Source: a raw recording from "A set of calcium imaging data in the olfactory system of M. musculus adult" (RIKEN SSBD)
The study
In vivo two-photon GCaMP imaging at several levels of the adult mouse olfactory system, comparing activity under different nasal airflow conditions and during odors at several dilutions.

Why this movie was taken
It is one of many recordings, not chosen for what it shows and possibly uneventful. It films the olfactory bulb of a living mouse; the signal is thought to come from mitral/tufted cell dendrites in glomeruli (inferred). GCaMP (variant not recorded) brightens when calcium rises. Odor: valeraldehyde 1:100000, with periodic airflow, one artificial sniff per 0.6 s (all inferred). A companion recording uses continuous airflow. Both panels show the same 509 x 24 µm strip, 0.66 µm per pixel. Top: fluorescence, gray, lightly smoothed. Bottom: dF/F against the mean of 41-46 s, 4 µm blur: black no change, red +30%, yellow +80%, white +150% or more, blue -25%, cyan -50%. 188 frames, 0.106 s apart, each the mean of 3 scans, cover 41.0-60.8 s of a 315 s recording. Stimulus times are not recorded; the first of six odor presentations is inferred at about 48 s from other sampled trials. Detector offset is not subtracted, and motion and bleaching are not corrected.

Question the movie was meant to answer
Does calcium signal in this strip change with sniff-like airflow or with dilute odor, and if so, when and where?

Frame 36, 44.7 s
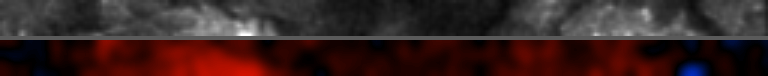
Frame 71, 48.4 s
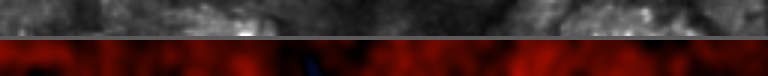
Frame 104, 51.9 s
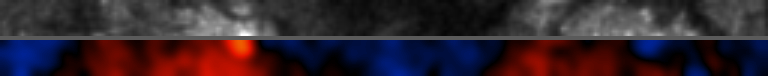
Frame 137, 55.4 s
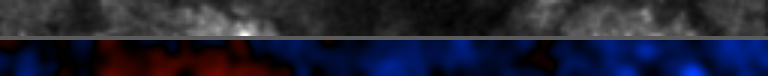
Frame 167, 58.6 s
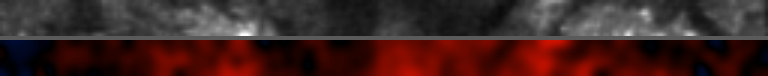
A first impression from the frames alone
One cell-like profile becomes prominent after the odor and grows relative to a suppressed surround. Seen: at 50.0 s the remaining odor signal is centred mostly beside this profile, in neuropil. At 50.5 s the profile stands out alone; it is stronger at 51.2 and 51.7 s while tissue around it is well below its mean, strongest at 51.9 s on a sniff peak, and fading over 52.2-55.1 s. The grayscale shows a round body with a dark border. The build-up after odor suggests an offset or rebound response rather than slow decay. Inference: a juxtaglomerular cell released from inhibition, or sustained firing after excitation; it still follows the sniffs. The notes report raised calcium but not the delayed growth.

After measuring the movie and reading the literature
One cell lights up after the odor response
In one mouse olfactory bulb strip, one cell-sized spot beside an odor-driven glomerulus brightened as the glomerulus switched off and peaked about two seconds later, in both of the two recordings available.

What cannot be tested comes first. The files hold one odor presentation per recording, without stimulus times, varied odor durations or a cell label. That the response is locked to odor offset is therefore inferred.

What is seen: one round, cell-sized profile brightens late, in 2 of 2 recordings. In the main movie its uncorrected signal rises about 60% in each odor sniff, falls to about 10% near 50.0 s, then climbs to a 51.2-51.9 s plateau and fades over seconds. With local background removed the late rise is 0.72, against a pre-odor SD of 0.035. In the dF/F panel, free of the gray panel's display floor, it is about 0.35-0.42. The neighboring glomerulus falls to half at 49.8 s; the profile reaches half at 50.5 s. In the companion with continuous airflow these are 49.7 and 50.65 s.

Chance and artefact are unlikely. None of 64 pre-odor windows per movie reaches 0.3, and the profile ranks first among 621 and 669 positions, although one unrelated site in the main movie reaches 0.40 relative to its flanks. Shifts are small and neighboring structures change by under 8%. Three-scan averaging and display smoothing cannot create a two-second delay. Cropping to 24 um cuts the cell, spatial smoothing mixes in neighboring light, and the 20 s excerpt hides the other trials. A very local depth change remains possible.

Two parts of the first report fail. Tissue just left of and below the profile is not suppressed in the main movie; the blue frames shown were mostly sniff troughs. It is mildly lower in the companion. And the cell does not clearly follow sniffs: its modulation equals that of its dark rim.

The best reading is an offset or rebound response in one glomerular-layer cell (about 65%). A long-latency response to odor onset (about 20%) fits the timing almost equally well. Inhibition during the odor, which rebound would need, is undecided: the corrected value runs from -0.50 to +0.10 with the background model. The companion's later bumps also fit a slow excitability change.

The nearest known work is PMC3578271, which reports juxtaglomerular OFF cells, verified with three odor durations, and inhibited cells that rebound. PMC4219419 finds off-responses rare in glomerular interneurons and absent in almost 1000 external tufted cell-odor pairs. What is left as new is small: one cell with similar timing under two airflow modes. The source paper was not found by search and may show it. This is a replicated example of a known kind.

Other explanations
1. Long-latency ON response locked to odor onset, about 20%. For: onset-to-rise interval is as constant as offset-to-rise in the two recordings. Against: the rise starts as the glomerulus switches off. Needs varied odor durations; not runnable.
2. Spontaneous slow activity that coincided, about 5%. For: further slow bumps follow in the companion; only one presentation per recording. Against: 0 of 64 pre-odor windows reach 0.3 in either movie, and half-rise agrees within about 0.1 s.
3. Movement or focus artefact, about 4%. For: no motion correction; profile cut by the strip edge; brightening only loosely matches the baseline shape. Against: small lateral shift, neighbors change by under 8%, repeated in the companion. A very local depth change is not excluded.
4. Slow decay or slow filling after an odor-time response, about 4%. For: raw signal rises during odor, and the dF/F panel's binned dip is shallow in the main movie. Against: raw trace dips to about 0.1 then climbs higher; most of the odor-time part fits spread of neighboring light.
5. Slow non-neuronal calcium, about 2%. For: lasts seconds. Against: the record infers a neuronal label. Not tested.

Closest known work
Nearest: PMC3578271 (opened). Two-photon imaging with synthetic dyes in mouse: 3% of responding juxtaglomerular cells are OFF cells, with three odor durations proving offset-locking; 12% are inhibited, and 4 of 7 recorded electrically rebounded above baseline; cell bodies show much weaker sniff modulation than glomeruli. Same: glomerular-layer cell, rise after odor, weak sniff modulation. Differs: GCaMP, dilute valeraldehyde, two airflow modes, one cell, no duration test. Left as new: only the similar timing of one cell under two airflow modes.
PMC4219419 (passages opened): off-responses occasional in mitral cells, rare in glomerular interneurons, none in almost 1000 external tufted cell-odor pairs.
PMC6397951 (passages opened): glomeruli with slow-rising signals peaking long after offset; a minority of juxtaglomerular cells stay active after offset.
PMC6597857 (passages opened): artificial inhalation; periglomerular/short-axon responses mostly brief and early; no offset response seen in those passages.
PMC13379368 (passages opened): periglomerular cells in awake mice, post-odor window defined; no matching result seen.

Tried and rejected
Adjacent suppression as the cause of the contrast: rejected for the main movie by averaging over whole sniffs; mild in the companion. Sniff-following by the cell: accounted for by bleed-through. Lateral motion: simulated, too small. Saturation: absent at the profile. Inhibition during odor: four background models disagree in sign, so not claimed. Added on review: own-trace and position nulls, neighbor-stability check. A check's script failed on a library argument and was replaced by a check.

